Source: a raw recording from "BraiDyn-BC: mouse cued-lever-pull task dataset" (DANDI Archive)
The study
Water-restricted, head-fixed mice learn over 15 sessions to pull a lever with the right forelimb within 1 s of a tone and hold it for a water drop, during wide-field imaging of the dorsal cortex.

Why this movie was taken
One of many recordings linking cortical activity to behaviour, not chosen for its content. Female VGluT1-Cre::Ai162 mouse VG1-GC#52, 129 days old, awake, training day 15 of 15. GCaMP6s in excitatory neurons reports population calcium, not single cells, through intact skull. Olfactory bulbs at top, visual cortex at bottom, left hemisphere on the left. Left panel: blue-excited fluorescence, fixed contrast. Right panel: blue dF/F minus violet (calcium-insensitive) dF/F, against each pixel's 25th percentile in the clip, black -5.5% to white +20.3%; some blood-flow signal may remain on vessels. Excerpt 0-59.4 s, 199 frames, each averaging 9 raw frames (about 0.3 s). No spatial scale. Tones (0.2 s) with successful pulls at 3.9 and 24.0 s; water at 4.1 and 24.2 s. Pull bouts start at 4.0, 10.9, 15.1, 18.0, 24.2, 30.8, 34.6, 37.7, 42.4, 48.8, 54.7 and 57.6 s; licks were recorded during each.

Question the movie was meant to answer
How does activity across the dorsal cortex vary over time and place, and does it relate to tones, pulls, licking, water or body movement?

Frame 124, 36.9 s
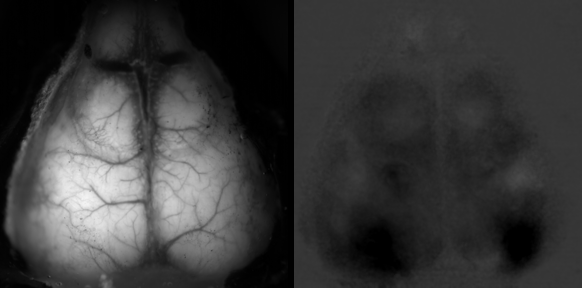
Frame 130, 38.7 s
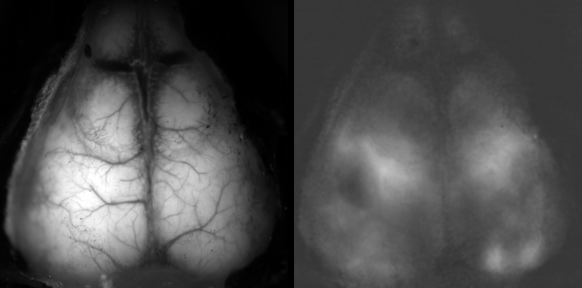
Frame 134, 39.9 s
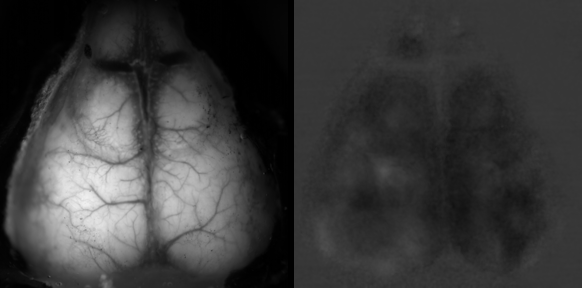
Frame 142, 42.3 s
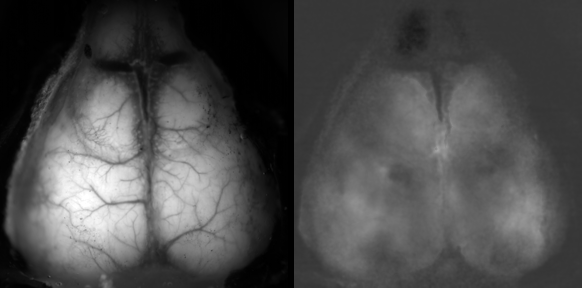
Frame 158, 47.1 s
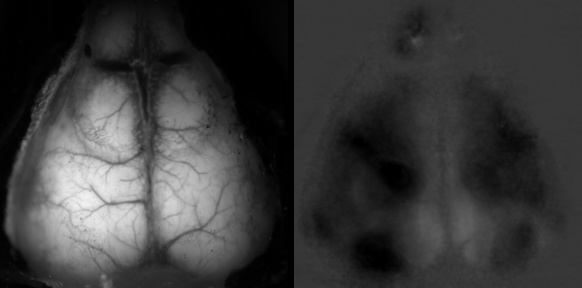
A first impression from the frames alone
Recurring paired visual dips, sometimes separate from the limb dip. Seen: compact, nearly symmetrical dark patches recur in visual cortex at 36.9-37.2, 40.5, 47.4 and 59.4 s. At 59.4 s the left limb core is still active. The notes find that blue fluorescence itself falls at 47.4 and 59.4 s. Inference: a bilateral, area-specific loss of excitation could come from eyelid closure, an eye movement, or a low-arousal visual state after movement. Such a state could contain oscillations too fast for 0.3 s bins.

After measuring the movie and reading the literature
Paired visual-cortex dips, often when mouse is still
In mice doing a lever task in the dark, the visual areas on both sides of the brain repeatedly go quiet together for about a second, usually while the animal is moving little, which fits the known ebb and flow of brain activity with movement and alertness better than the eyes closing, although the eyes were not checked.

The decisive tests, pupil, eyelids and raw-rate traces, could not be run, so the cause is not shown. What is shown is that the dark paired patches are real. All four listed events are present in the corrected signal and, more modestly, in the unclipped blue fluorescence, which falls about 5-7%. Noise is below 0.1% and the image does not shift. The picture exaggerates them: the display bottoms out at -5.5%, so sharp outlines and equal depths are partly clipping. A similar dip occurs at 17.7 s, before the stated range.

The pairing is general. In six movies from four mice, both hemispheres fall in 37 of 41 low bouts. Low bouts exist in any trace by definition; their bilaterality is the finding, and it matches published bilateral ongoing activity.

The limb claim is thinner than it looked. At 59.4 s the left limb area is active but the right is not. Only one of eight bouts in this movie, and none of six chosen on blue, has clearly ordinary limb activity; across movies it is 7 of 41.

The commonest companion is stillness. In the five task movies, 27 of 34 troughs fall when movement is below its median, and four of five are low just before pulls. This is a tendency with real exceptions. The frame-level test passes in four of six movies on either signal and in only three on both. It fails at rest, where the apparent correlation came from a few movements. One mouse, rec_16130971, shows no correlation and no pre-pull low. The 59.4 s dip itself comes in an active bin. A published single-cell study also finds weaker running effects on visual excitatory cells in darkness.

Loss of light by eye closure is unlikely, because imaging was done in darkness with light kept from the eyes; eye-related signals of other kinds are untested. The arousal part of the first reader's interpretation survives as inference: the authors write that visual cortex matched pupil dilation in their example session, and wide-field voltage imaging links V1 to arousal. The proposed 3-6 Hz rhythm is invisible after nine-frame averaging.

I conclude that these are probably the low phases of ordinary bilateral, state-linked activity (about 0.65). What remains open is the minority of visual dips, including those at rest, that neither stillness nor limb cortex accounts for.

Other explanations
(1) Separate visual low-activity state, with or without 3-6 Hz rhythm, about 0.12. For: 7 of 41 bouts have ordinary or high limb activity; resting bouts do not track stillness. Rhythm untestable: 0.3 s averaging nulls 3.3 Hz and Nyquist is 1.67 Hz. Larger frame-to-frame jitter in low frames in 5 of 6 movies says nothing about frequency.
(2) Eyelid closure, gaze shift or non-visual eye signal, about 0.08. Untested. Against a loss of light: tasks and imaging in darkness, carbon-filled gaps and a light shield. Stray light and saccade-linked signals in the dark not excluded.
(3) Haemodynamic or display artefact, about 0.05 for the events. Blue falls too, and dips remain after a local violet fit (residual z -1.6 to -2.2 at listed events), but that fit is poor (r 0.11-0.32). 54.0 s is mostly correction (blue -1.9%).
(4) Post-movement suppression, about 0.05: published as depolarisation then hyperpolarisation; suits 59.4 s, 1.5 s after a pull. Pull-aligned visual z in main also falls to -0.68 at 2.4 s after a pull, so it may contribute.
(5) Something else, about 0.05. Troughs after visual-only flashes were not deeper than chance in any of 6 movies (lowest p 0.051).

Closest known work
Nearest: PMC6510533 (opened, passages): ongoing wide-field activity is largely bilateral without overt movement, less so in monocular V1. Same symmetric fluctuation; low phase not singled out.
PMC5883328 Shimaoka 2018 (opened, passages): arousal depolarises V1 then hyperpolarises it, wide-field voltage. Running and voltage, not lever pulling and calcium.
PMC12307678 (opened, passages): same data, VISp matches pupil.
PMC5030095 Pakan 2016 (opened, passages): fewer V1 excitatory cells respond to running in darkness (28% vs 47%). Partly against a strong movement effect here.
PMC8324299 (opened, passages): widespread bilateral activity with movement.
PMC12894671, PMC8018737 (opened, passages): 5 Hz bouts in V1; not comparable at this frame rate.
PMC9534749 (search abstract only): non-visual saccade input to V1.
Left as new: only the separate description of brief paired visual dips in darkness, and the minority not matched in limb cortex.

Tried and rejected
Drift and noise: not the cause. Clipping: 9-43% of pixels in low frames, so key tests repeated on unclipped blue. Local violet refit: dips remain, fit weak. Flash-then-trough: no effect. Jitter as a proxy for rhythm: uninformative. Limb-independent frames: 2-15 of 30 lowest per movie.
Limits: ROIs placed by eye from variance and low-percentile maps, so core depth is partly selected; dips are defined as lowest 10%, so every movie must yield some, and bilaterality, not existence, is the informative count. Movement known only in 2-s means. Baseline is the 25th percentile of a 59 s clip, so 'below baseline' is relative. Nine-frame averaging can hide fast structure but cannot create a paired 1 s fall in blue. A check failed on an import.

